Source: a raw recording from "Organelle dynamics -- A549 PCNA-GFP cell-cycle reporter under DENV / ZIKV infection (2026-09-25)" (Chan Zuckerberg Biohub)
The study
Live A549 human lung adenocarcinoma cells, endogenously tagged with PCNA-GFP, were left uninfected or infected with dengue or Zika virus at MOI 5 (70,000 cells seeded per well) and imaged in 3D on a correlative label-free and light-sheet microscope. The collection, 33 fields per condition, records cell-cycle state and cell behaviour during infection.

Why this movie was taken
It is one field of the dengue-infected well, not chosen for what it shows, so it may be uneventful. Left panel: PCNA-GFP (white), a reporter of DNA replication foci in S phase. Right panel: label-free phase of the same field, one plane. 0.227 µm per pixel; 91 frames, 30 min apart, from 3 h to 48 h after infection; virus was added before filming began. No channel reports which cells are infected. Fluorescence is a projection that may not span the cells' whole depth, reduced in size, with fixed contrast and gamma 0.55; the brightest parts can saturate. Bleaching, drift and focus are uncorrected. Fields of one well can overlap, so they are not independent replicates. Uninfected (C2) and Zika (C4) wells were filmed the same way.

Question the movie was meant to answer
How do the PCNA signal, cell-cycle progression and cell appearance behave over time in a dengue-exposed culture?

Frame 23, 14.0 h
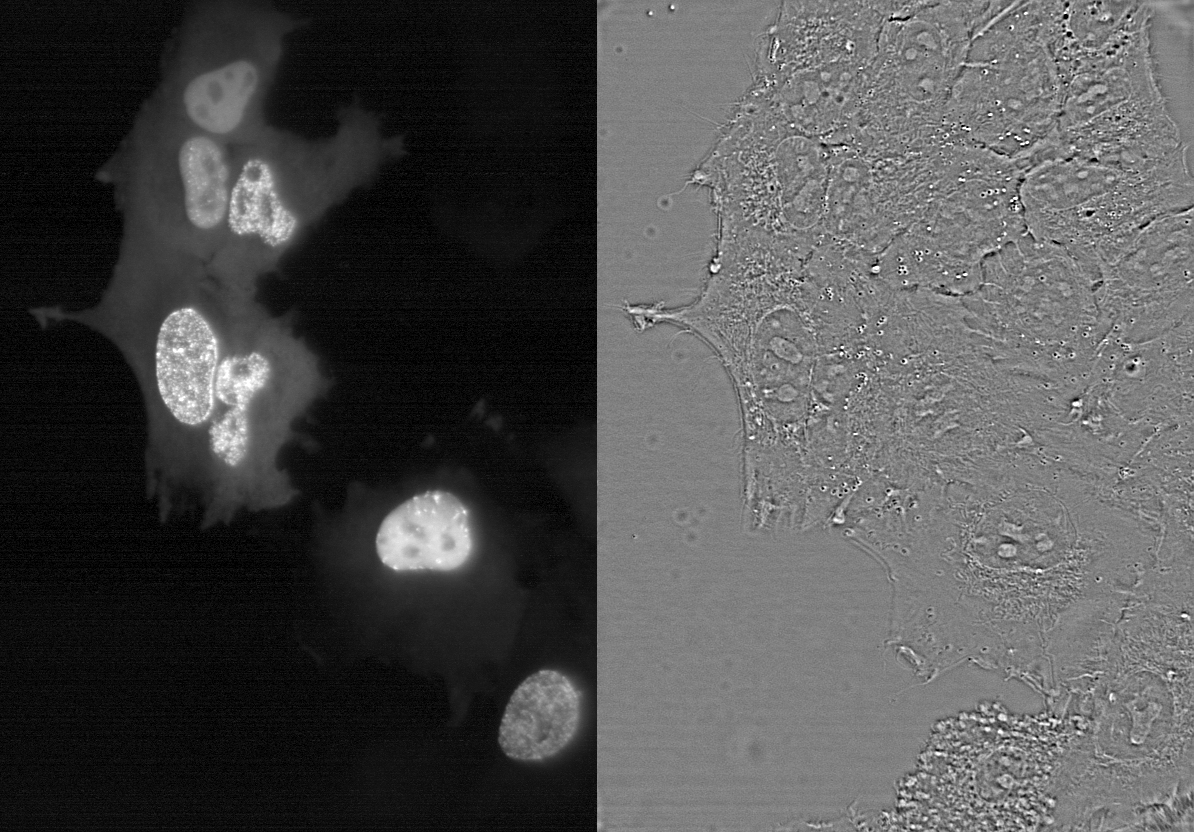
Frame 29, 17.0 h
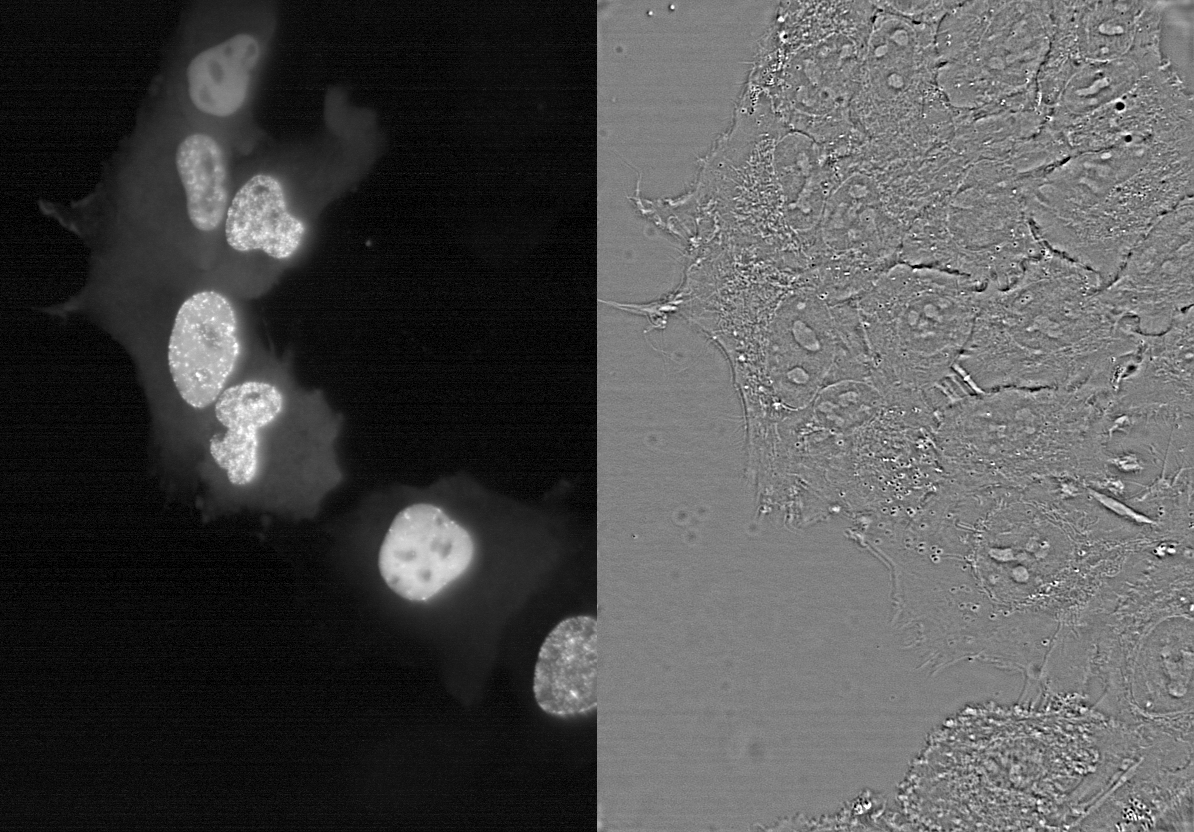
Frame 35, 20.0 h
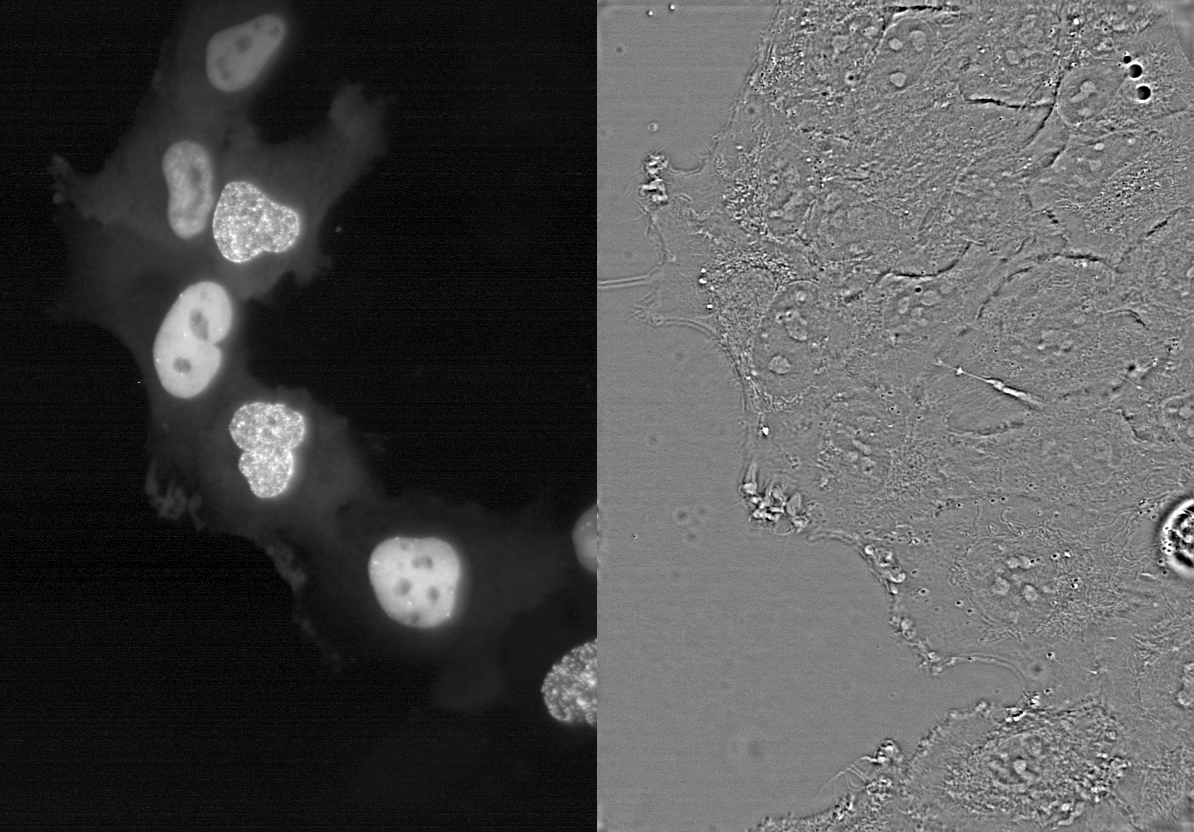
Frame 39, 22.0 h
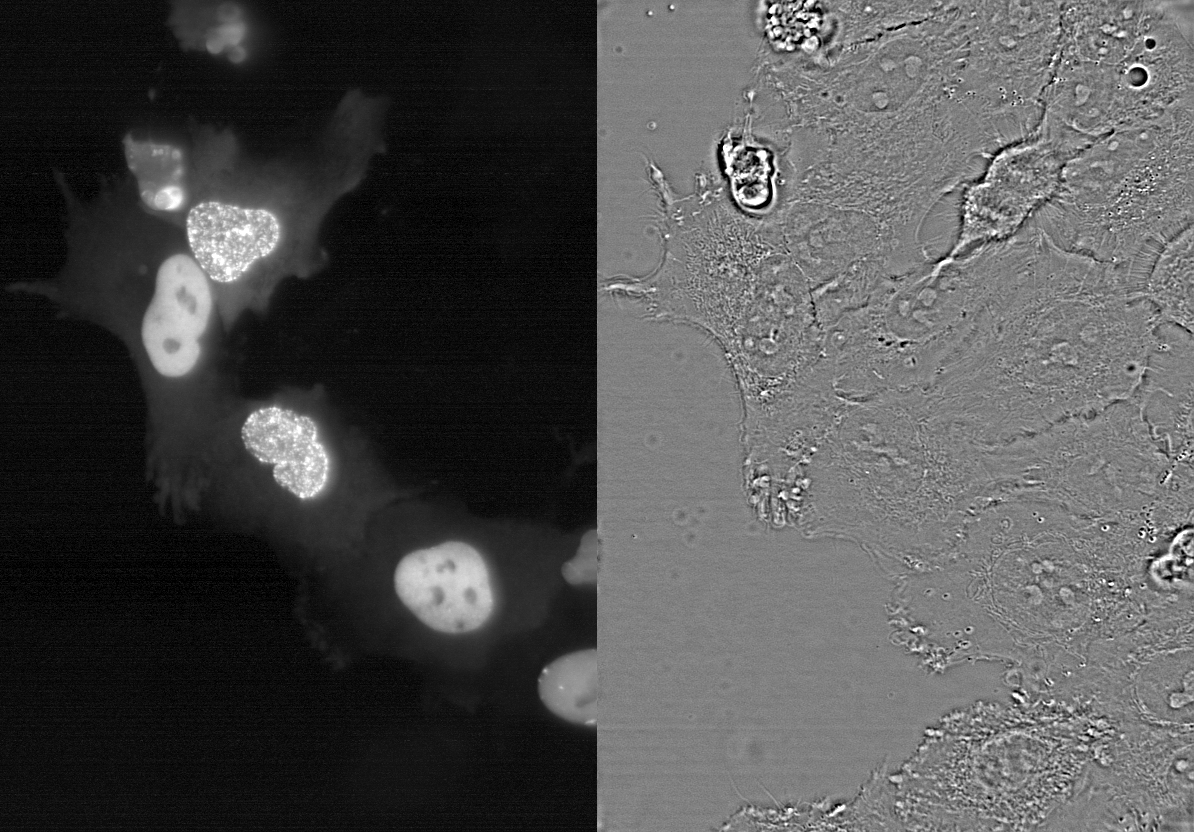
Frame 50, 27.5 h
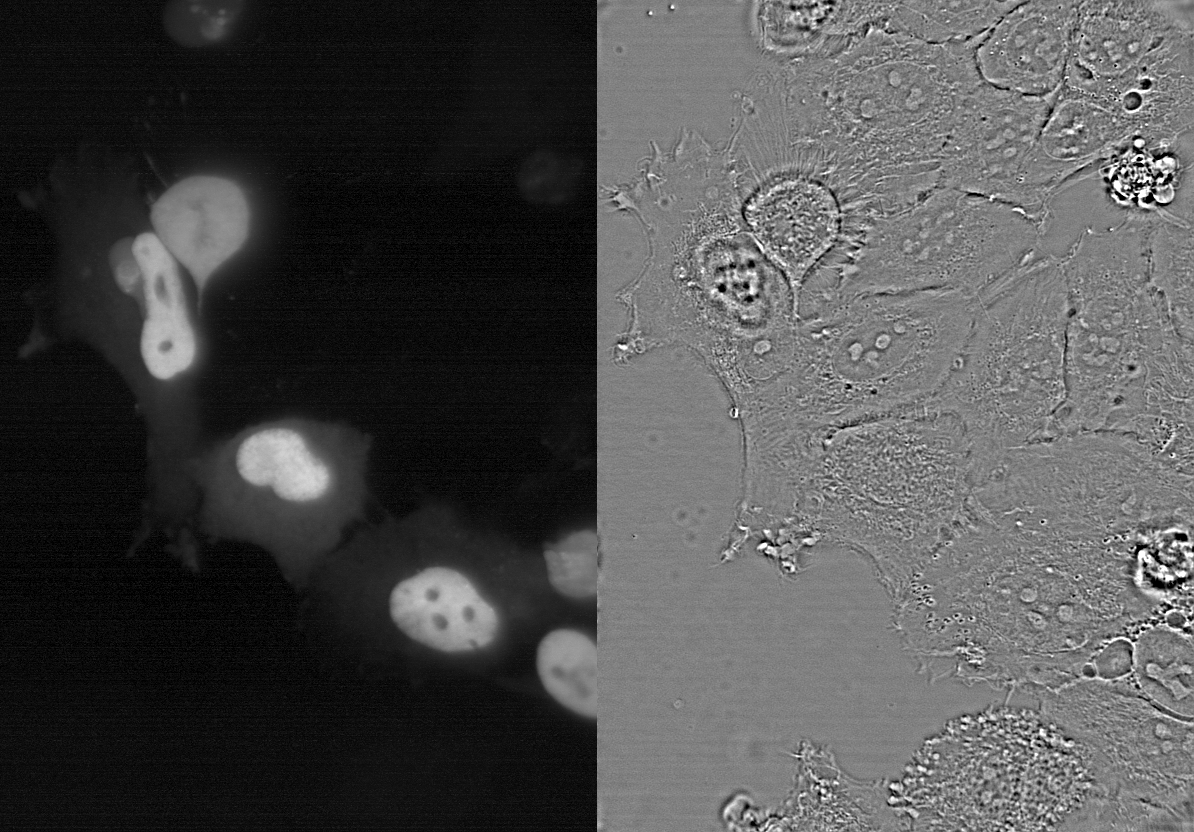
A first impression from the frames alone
Post-replicative cells either divide within about 2.5 h or stall for 10-19 h and then die. Frames: four cells divide 1.5-2.5 h after their last foci. Three others release PCNA at about 13-14, 20 and 22 h, stay smooth and undivided, and then collapse or fragment at 29.5, 30 and 40-41 h. No labelled cell divides after an intermediate delay. Established: unrepaired damage or stress kinases can hold cells in G2. Inference: a checkpoint decision soon after S phase separates fast dividers from cells that stall and die. Dengue may be involved, but infection is unmarked. The sample is seven cells, and the margin cell's death is inferred from its sudden collapse.

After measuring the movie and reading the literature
Dengue-exposed cells often finish DNA copying, never divide
In one dengue-exposed well, 10 of 18 followed cells whose DNA-copying spots had vanished never divided and 9 of those died, whereas 20 of 21 such cells in one uninfected well divided; but the waits before death ran from about 3 to 19 hours, so the clean 'divide fast or stall 10-19 h' split is not real.

What could not be tested comes first: there is one well per condition, no marker of infection, of G2 or of DNA damage, and Zika was not opened. Cause and mechanism are therefore untested, and the statements below cover only the labelled cells followed in six fields.

The first reader saw four PCNA-GFP cells divide soon after their replication foci vanished, and three stay smooth, undivided, and die. In the pixels this is largely right. The four reach mitosis 2.0-3 h after their last foci; the three die or vanish after about 10.5, 15.5-17 and 18.5 h. The margin cell's death is inferred from a one-frame disappearance, and the central cell keeps PCNA specks until about frame 44, so its S phase does not end cleanly.

The broader claim, a fork with nothing between, came out against. In two further dengue fields one cell divides at 5.5 h and others die after about 3, 3-4, 9, 10.5, 13 and 18 h; one survives. Uninfected cells take 2-6.5 h, so intermediate delays are normal.

What survives the control is failure to divide: 10 of 18 dengue-well cells against 1 of 21 uninfected (p = 0.0008, a check, sisters counted as independent). Nine of the ten died. Only eight outwaited the longest uninfected interval; two died at 3-4 h and may not have stalled. Timing matters: 5 of 5 cells ending S by 9 h divided, but 3 of 13 ending it from 12.5 h on, against 16 of 17 uninfected cells in that window. The window was chosen after seeing the data.

The best reading, an inference, is a growing failure to enter mitosis as exposure proceeds, with death on its own clock. Death also strikes two post-mitotic daughters at about 21-22 h and a cell that still has foci. Evidence against a simple G2 arrest: some cells lose foci without the bright late-S pattern, one regained faint foci, and one uninfected cell skipped mitosis and formed foci again. Late divisions at 27.5-28 h show that the block is incomplete.

The projection may miss planes and shift the date of last foci, but it cannot merge daughters or create fragmentation that phase also shows.

The record reports nothing on this. The nearest paper opened follows HIV Vpr G2 arrest live in HeLa; Zika in neural progenitors instead drives unscheduled mitosis. What is left as new is single-cell PCNA timing in a dengue-exposed culture: a new case of a known kind, needing independent wells and an infection marker.

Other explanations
1) Early binary checkpoint decision, the first reader's view (~5%): predicted an empty middle; contradicted by divisions at 5.5 h (dengue) and 4.5, 5.0, 6.5 h (uninfected) and deaths at 3-9 h. No checkpoint marker.
2) S phase shut off unfinished rather than G2 arrest (~20%): four cells in the other dengue fields, three non-dividers (0353 two, 0155 one) and the excluded cell that died with foci, show only fine or weak foci near the end (index ~0.3-0.55), and the main central cell keeps specks ~10 h. Against: at least four non-dividers showed bright late-S foci first; some uninfected dividers also peak low (~0.55-0.6), and saturation confounds the index.
3) Mitotic skipping into a tetraploid G1-like state (~8%): seen in 1 of 21 uninfected cells (0168, smooth f22-f35, foci again from f36); the dengue cell whose faint foci return f42-48 could be another. Smooth PCNA does not prove G2.
4) Well effect or light toxicity, not virus (~12%): identical filming gave no labelled death in 3 uninfected fields, against light alone; with one well per condition a well effect cannot be excluded.
5) Projection, focus or bleaching artefact (<3%): the projection may miss planes, which could hide last foci and shift a date by a frame or more, but cannot turn two daughters into one nucleus or produce fragmentation also visible in phase; neighbours in the same frames kept foci and divided. 30-min sampling is shorter than the division sequences seen.

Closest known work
Nearest opened: PMC3899331 (passages), live Fucci imaging of HIV Vpr in HeLa. ~55% of tracked cells were held in G2 for at least 24 h and 6.1% died in G2; its abstract says Vpr does not induce apoptosis at S or G2. Same: virus-linked failure to enter mitosis followed live in single cells. Differs: one HIV protein, HeLa, phase reporter. What is left as new: the single-cell PCNA timing in a dengue-exposed A549 well, with death directly from the undivided state.
PMC9093132 (opened, passages): Zika in neural progenitors; DNA damage without checkpoint activation, unscheduled mitotic entry. A flavivirus effect at the same transition in the opposite direction.
PMC13462168 (opened, passages): DENV-4 causes DNA damage and suppresses repair genes in HUH-7/Vero. Possible cause, untested here; no single-cell timing in the passages read.
PMC5464964 (opened, passages): endogenous PCNA reporter; loss of granularity marks S/G2. Supports the readout; no virus.
Abstracts only: PMC5473577 (rotavirus S/G2 arrest), PMC3887112 (parvovirus blocks mitotic entry through cyclin B1 loss), PMC7029415 (G2 damage checkpoint fate), PMC12316910 (G2 damage gives mitotic bypass), PMC3966871 (dengue A549 proteome).

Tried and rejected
Rejected: an empty gap between fast division and long stall (fails in both other dengue fields and the controls). Not found: longer intervals in dengue cells that divide (2.5 vs 2.75 h, p = 0.23, n = 8 vs 20). Rejected: death specific to post-replicative cells. First tracker lost most cells from wrong seeds, replaced; cells with gaps (margin cell, top divider, 0133 upper cell, 0221 upper right, 0155 right) were dated by eye. One partly hidden 0168 division was dated by eye, and its daughters look fragmented, so abnormal divisions occur in controls too. Corrected: late-window uninfected count is 16 of 17, not 17 of 18. Unlabelled cells in the phase panel were not counted. Zika not tested.

